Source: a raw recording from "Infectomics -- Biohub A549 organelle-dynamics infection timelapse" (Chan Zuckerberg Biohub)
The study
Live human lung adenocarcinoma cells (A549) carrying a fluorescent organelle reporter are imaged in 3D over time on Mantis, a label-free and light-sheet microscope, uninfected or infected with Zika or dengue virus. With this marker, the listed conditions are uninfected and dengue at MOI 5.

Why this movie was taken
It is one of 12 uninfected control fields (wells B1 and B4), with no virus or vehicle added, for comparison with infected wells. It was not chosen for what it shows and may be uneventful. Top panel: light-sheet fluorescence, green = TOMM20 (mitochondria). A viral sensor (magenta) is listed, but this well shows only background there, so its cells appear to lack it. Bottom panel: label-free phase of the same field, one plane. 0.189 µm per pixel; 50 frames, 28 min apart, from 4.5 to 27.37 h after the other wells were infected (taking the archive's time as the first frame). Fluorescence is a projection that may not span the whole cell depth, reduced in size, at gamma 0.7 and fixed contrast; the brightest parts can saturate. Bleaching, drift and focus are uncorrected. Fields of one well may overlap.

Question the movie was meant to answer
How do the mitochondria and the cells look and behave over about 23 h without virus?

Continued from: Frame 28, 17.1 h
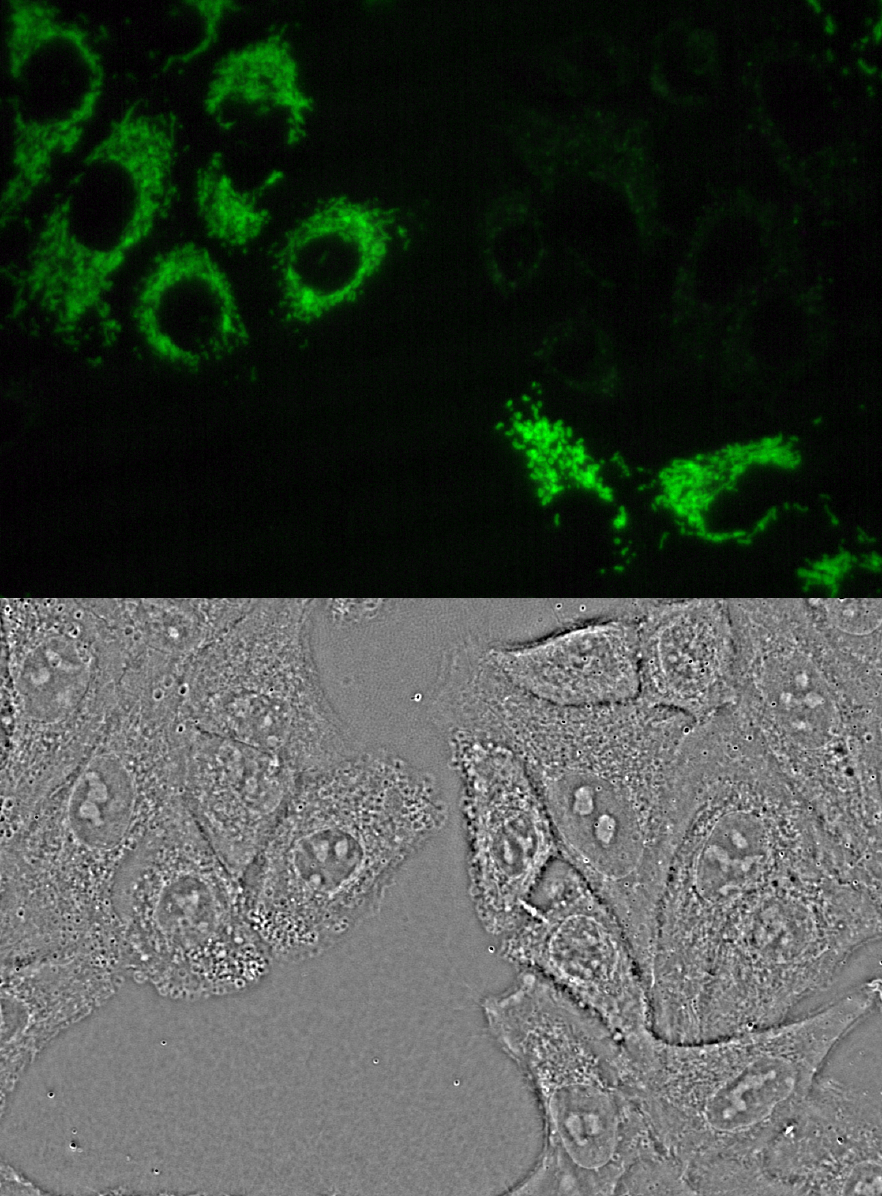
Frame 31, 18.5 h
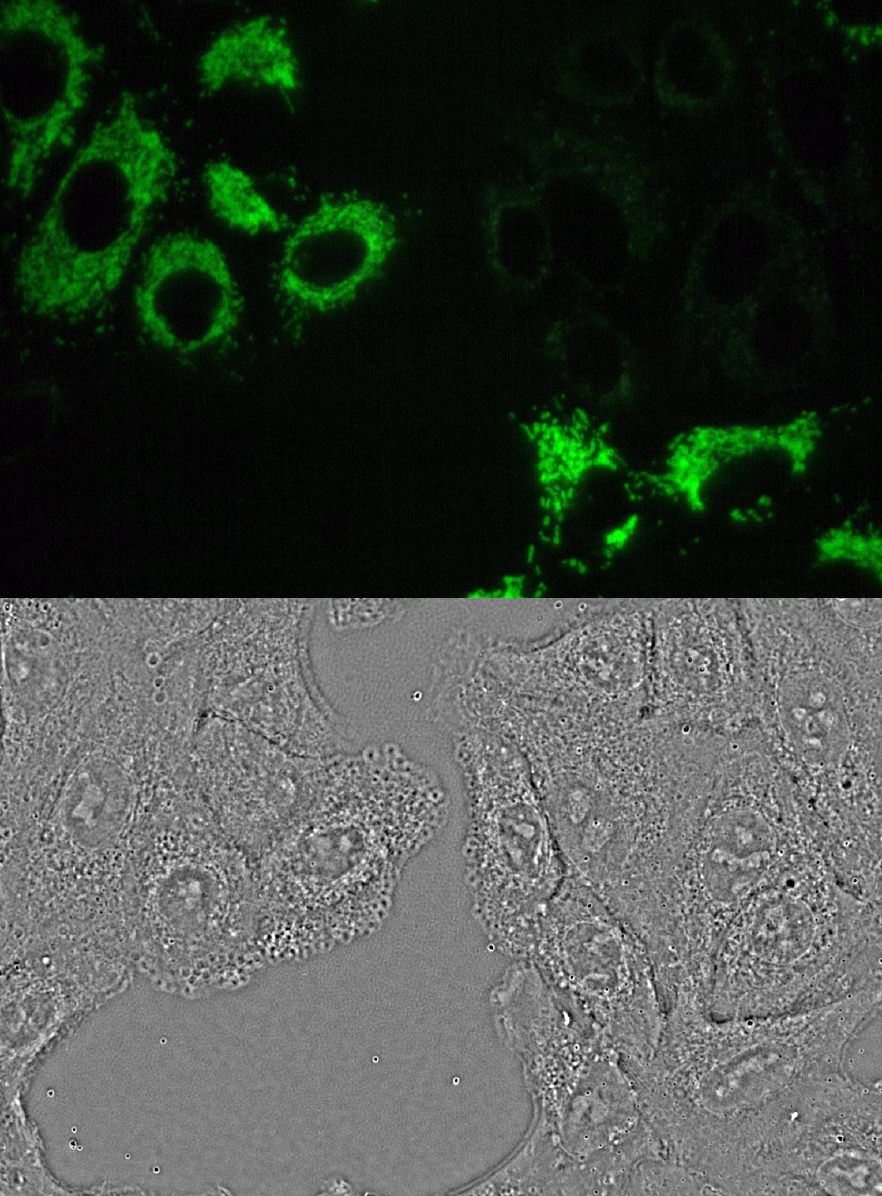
No further cell rounds up, so the recent daughters spend this interval spreading and rebuilding interphase structure. The uppermost right-island pair loses its steep free edges by 18.0 h, showing nucleoli and a straight shared border; phase reports its height, not whether junctions have formed. Between the gap-side sisters the bright bar is gone by 17.6 h, which fits abscission but could equally be the midbody leaving the focal plane.

The left island's newer daughters keep their caps and pull in the arms that reached around each nucleus, so polarity lasts at least about two hours after cleavage. The outer daughter flattens by 17.6 h, then turns coarse and scalloped again at 18.5 h, so its contraction is reversible and recurs.

In the right island, the inner daughter's mitochondrial arc almost surrounds the nucleus until 17.6 h, then breaks, leaving isolated pieces while the main network stays on one side; fission or tubule withdrawal could do this. The edge-cut cell regains some short rods and a cluster separates beside its nucleus, so its fragmentation may be easing, without death.

Nearby, a cell contracts behind a new steep border but keeps its nucleoli, so mitotic entry is unproven.

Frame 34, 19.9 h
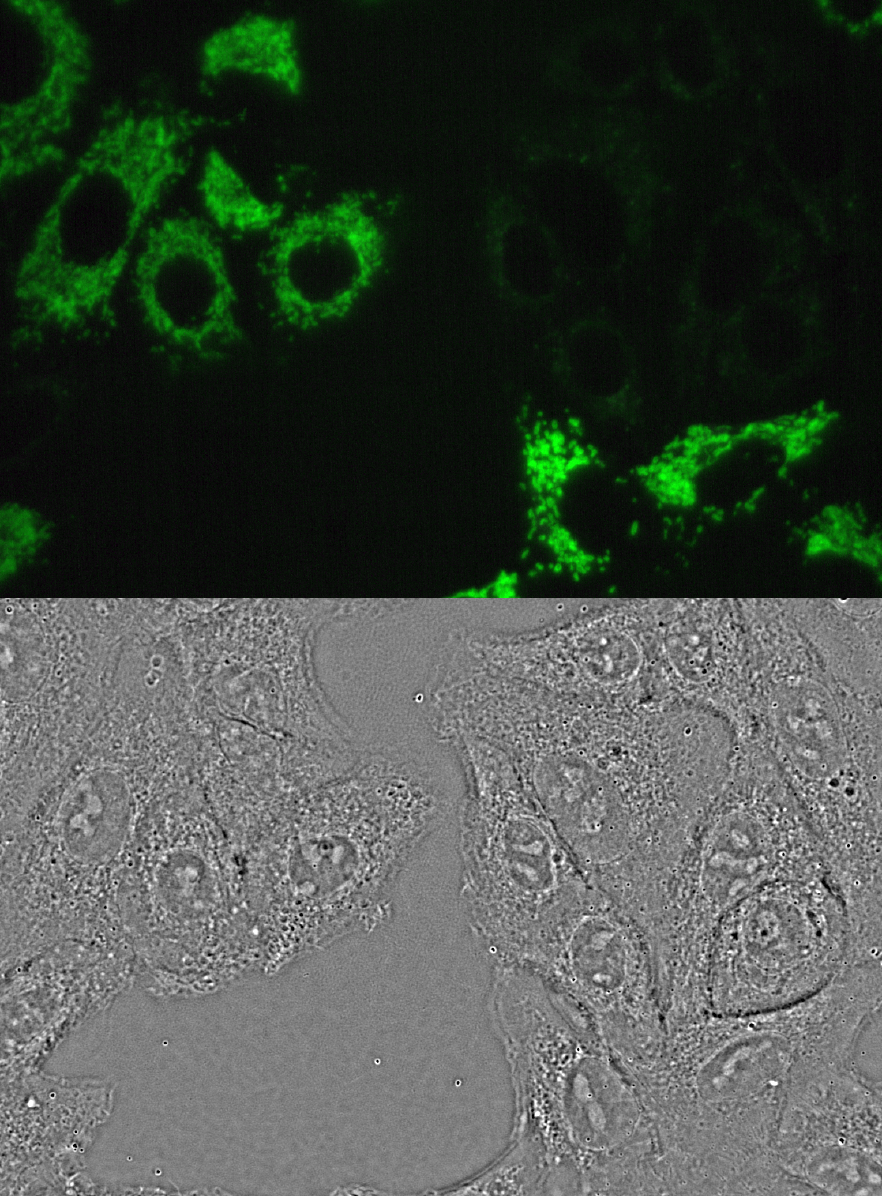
No cell divides or dies, and the recent daughters continue to flatten as their neighbours remodel contacts. The steep border between the uppermost right-island sisters fades by 19.4 h while both nuclei stay intact, so a raised edge between them has levelled. Beneath them, a large cell's organelle-poor lamella develops a sharp convex front, probably overlapping its neighbours.

In the edge-cut cell, the separated mitochondrial cluster rejoins the main mass as a crescent around the nucleus by 19.4 h. Its mitochondria remain mostly short, so they have regrouped without rebuilding a tubular network. The steep-edged contracting cell still has nucleoli after 1.4 h, so it has not yet lost its nuclear structure; it could be in a long contraction or slow mitotic preparation.

The left island's newer daughters keep their caps nearly four hours after cleavage. The outer daughter stays thick and scalloped at 19.0 h, then spreads a thin ruffled lamella by 19.4–19.9 h, ending its second contraction. At the left field edge, another reporter-positive cell pushes a blunt lobe into the gap at 19.0 h, then partly withdraws it by 19.4 h.

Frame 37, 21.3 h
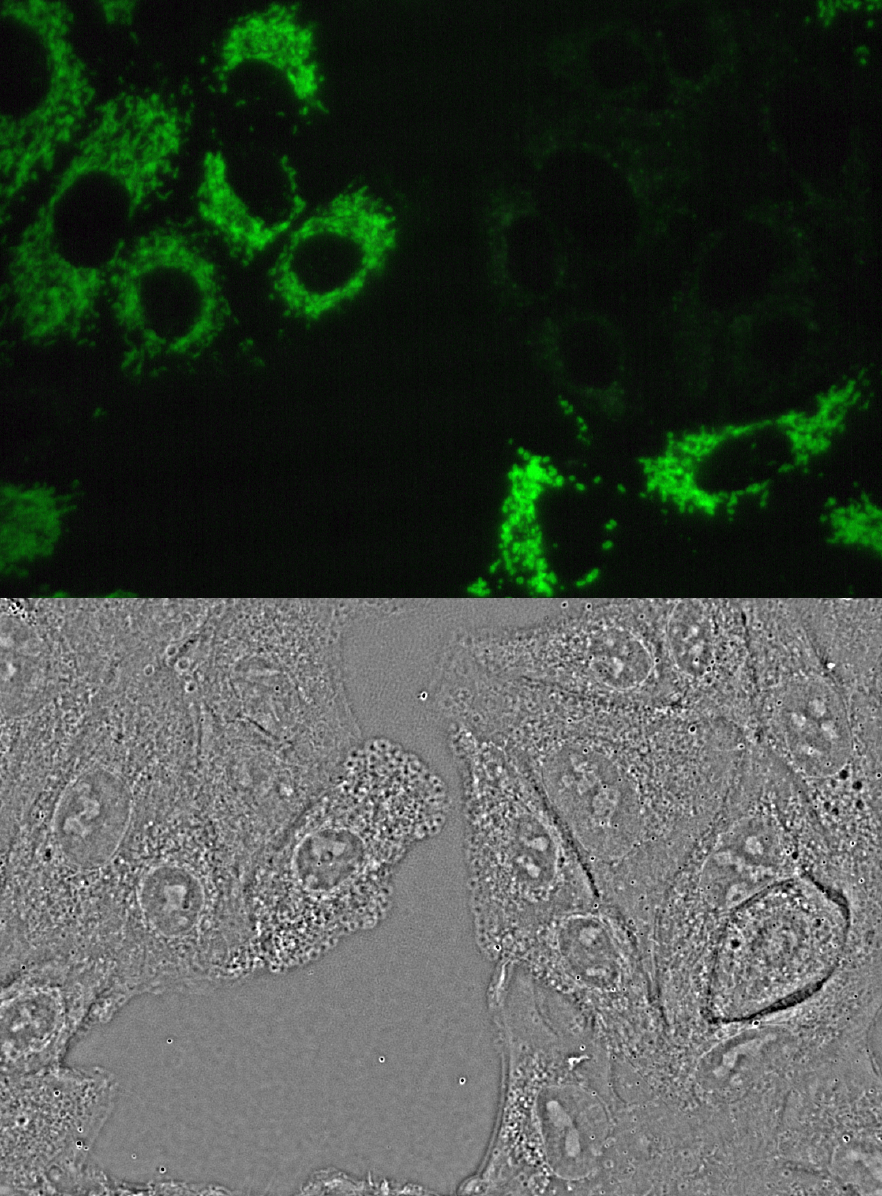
The outer daughter of the left island contracts for the third time since 16.6 h. It is still spread at 20.4 h, draws in a rounded front by 20.8 h, and at 21.3 h is thicker and coarsely granular with a scalloped, blebbed margin. Its scattered tubules retract into a compact perinuclear ring, as expected if mitochondria follow the shrinking cytoplasm. Raised actomyosin tension is the likely driver, and its return about two hours after the last episode suggests a repeating cycle. The nucleus and nucleoli remain intact, so neither mitosis nor death is established. Across the gap, the upper gap-side sister also narrows behind a steeper border.

The left island's newer daughters begin opening their caps about four to five hours after cleavage. The lower sends mitochondria around its nucleus from 20.4 h, and the upper extends arms by 21.3 h, so their polarity is also temporary.

In the right island, the inner daughter's broken mitochondrial arc nearly closes again, showing that the break was reversible. The edge-cut cell carries short mitochondria around its nucleus, redistributing them without rebuilding a network.

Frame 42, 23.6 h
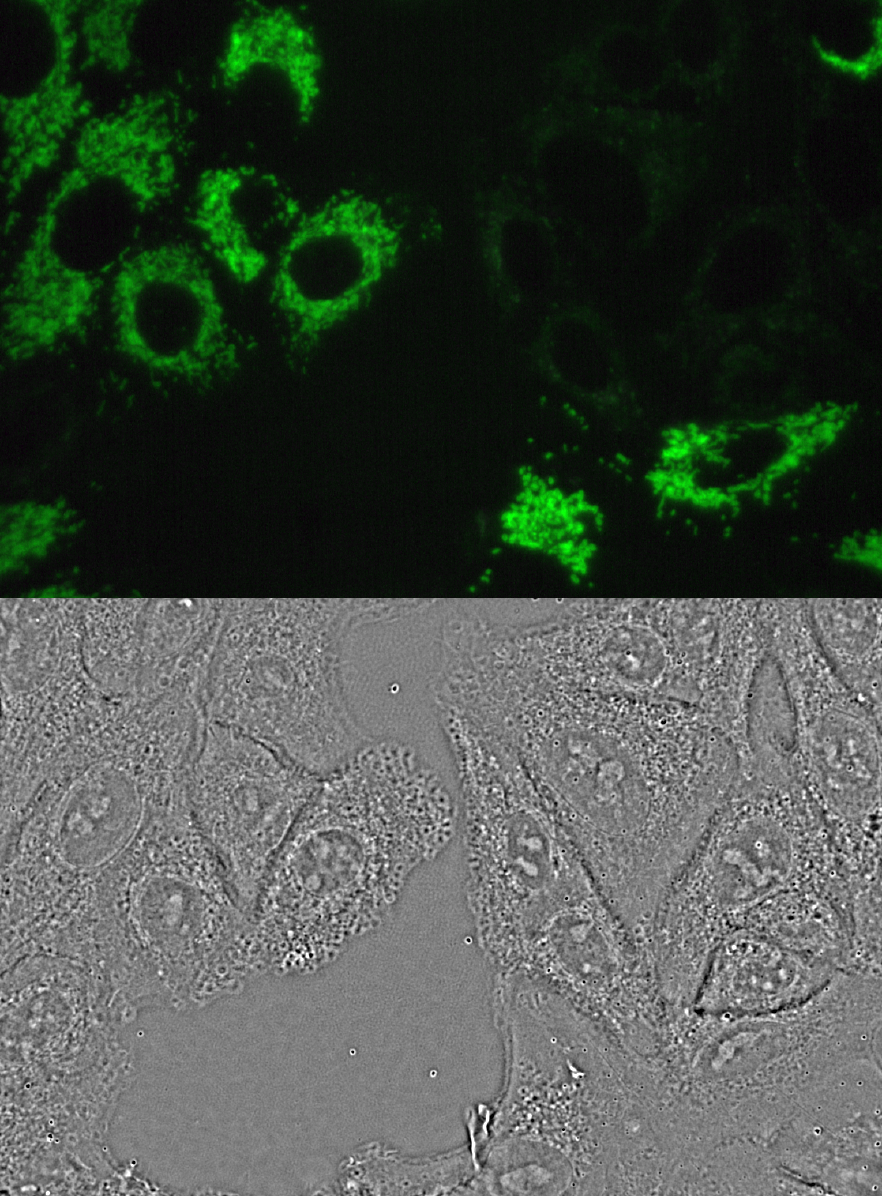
The steep-edged cell in the right island divides. It is a sphere at 21.8 h, two bodies by 22.2 h, and by 23.6 h both daughters are flattening, with nuclei and nucleoli again visible. It had stayed contracted with visible nucleoli for about three hours, so either its preparation was slow or the contraction was unrelated; full rounding was still quick.

The left island's outer daughter relaxes by 22.2 h into a flatter, ruffled cell, then turns coarse and thick again by 23.2 h without rounding or dying, about two hours after its previous contraction. This favours a reversible, repeating contractile cycle, and tubules extend from its mitochondrial ring again.

The lower newer daughter nearly closes its mitochondrial ring at 21.8 h, then reverts to a crescent as its borders steepen, so the opening of its cap was not a one-way step.

In the edge-cut cell, the nucleus shifts toward the field edge while short mitochondria and granules gather on its opposite side, probably through cytoskeletal repositioning.

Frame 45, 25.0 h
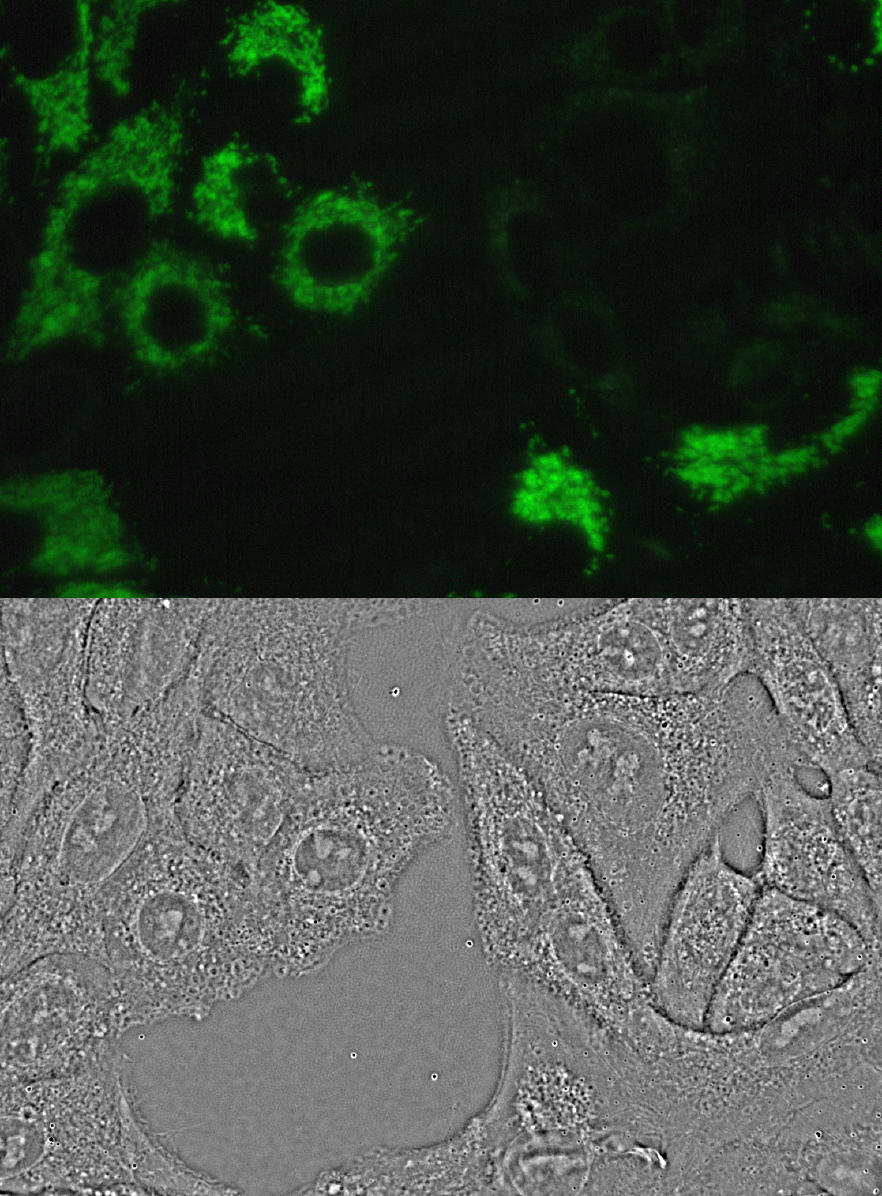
Two neighbouring cells in the right island divide almost in step. The one at the field edge draws into a pear shape by 24.1 h and is two bodies by 24.6 h. The spread cell below it is still flat at 24.1 h, a sphere on retraction fibres at 24.6 h, and apparently two flattening daughters by 25.0 h, flanking a small gap. Their reporter haze is fainter than that of the older sisters wedged beside them, which supports this pairing, though crowding leaves some doubt. Their withdrawal opens bare patches, while the older daughters below stay squeezed and steep-edged.

The reporter-positive inner daughter beneath them loses the upper arm of its mitochondrial ring by 24.1 h, before that sphere forms. Its nucleus shifts away from the dense mass, leaving a trailing arm along its lower side, probably through cytoskeletal repositioning. Blur at 25.0 h hides individual tubules.

In the left island, the outer daughter is still thick at 24.1 h and flat by 24.6 h, completing another reversible contraction. The lower newer daughter's borders relax too, yet its crescent remains, so steep borders alone do not maintain it. A reporter-positive cell near the left edge spreads inward.

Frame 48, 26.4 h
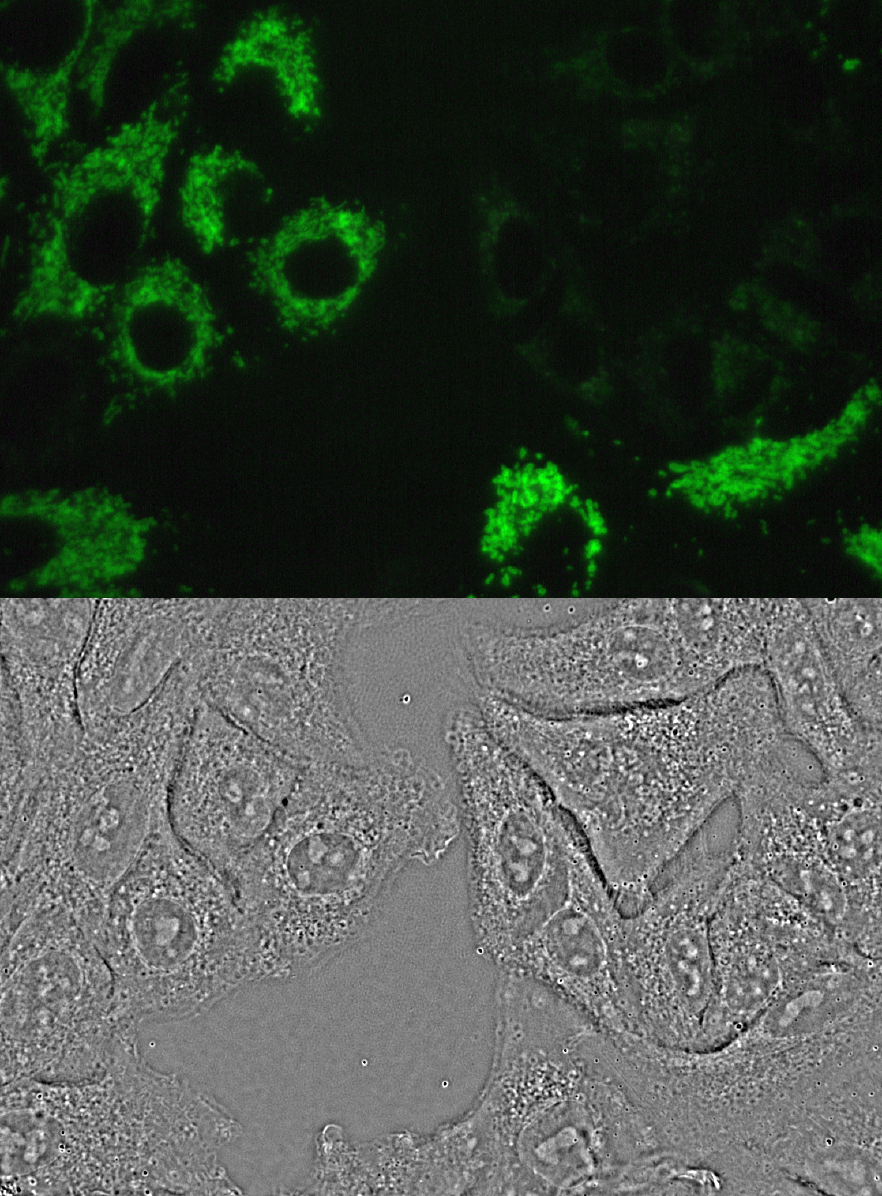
The large middle cell of the right island, beneath the uppermost pair, is probably entering mitosis. Its nucleus and nucleoli are clear through 26.0 h, but by 26.4 h the cell has contracted behind steep borders, opening bare substrate below it, and its nuclear outline is nearly lost. The faint reporter haze now reaches into the former nuclear area, as expected if the envelope is breaking down or the cell is thickening; without full rounding, contraction alone remains possible.

The newest daughters beneath it re-form visible nuclei by 25.5 h and close the gap between them by 26.0 h. The reporter-positive inner daughter's trailing arm merges with its dense mass into one band beside an elongated nucleus. In the edge-cut cell the nucleus moves back from the field edge, and short mitochondria arch around it, so that displacement was reversible.

In the left island, the outer daughter contracts again, coarse and scalloped at 25.5–26.0 h, then flattens with a ruffled edge at 26.4 h, keeping its roughly two-hour rhythm. The lower newer daughter turns steep-edged again with its crescent unchanged, while the bottom-left cell advances a lamella with mitochondria following behind.

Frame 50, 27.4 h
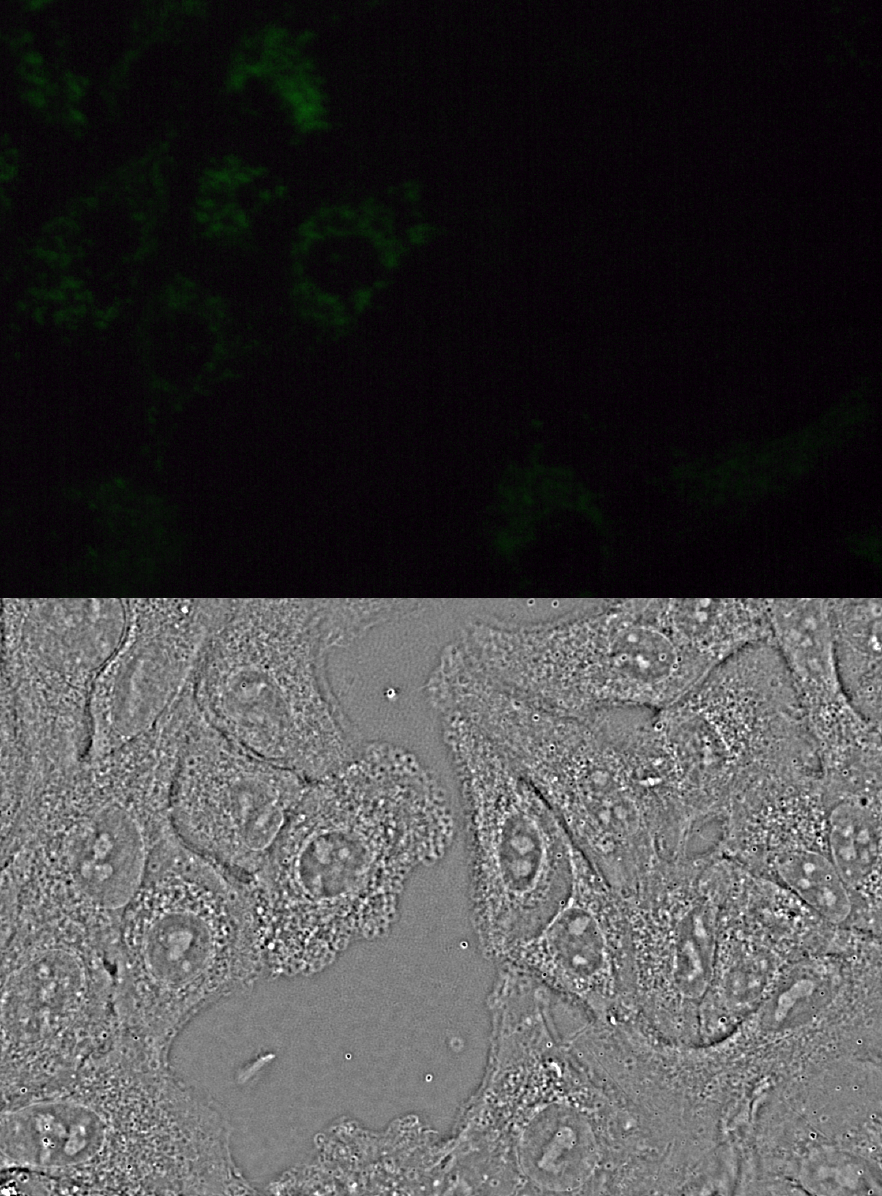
The large middle cell of the right island divides, confirming that its contraction at 26.4 h was mitotic entry. By 26.9 h it has cleaved into two blebbing bodies on retraction fibres, and by 27.4 h both have flattened and refilled much of the bare substrate. Cleavage so soon after the nuclear outline faded suggests the envelope had already broken down at 26.4 h. Blebbing probably reflects high cortical pressure during cytokinesis, and respreading along retraction fibres would explain the fast recovery.

The left island's outer daughter, still flat at 26.9 h, is again thick, coarsely granular and scalloped at 27.4 h with its nucleus intact. This is its sixth contraction since 16.6 h; they return about every 2.2 h, a rhythm its neighbours do not share.

The reporter dims abruptly in every cell at 27.4 h while phase shows them intact. Two other fields of this well dim in the same frame, so this is an imaging fault, not mitochondrial loss. Rings and crescents remain faintly recognisable, but fission cannot be judged. In this uninfected field, polarity, fragmentation and contraction thus vary widely without a clear death.

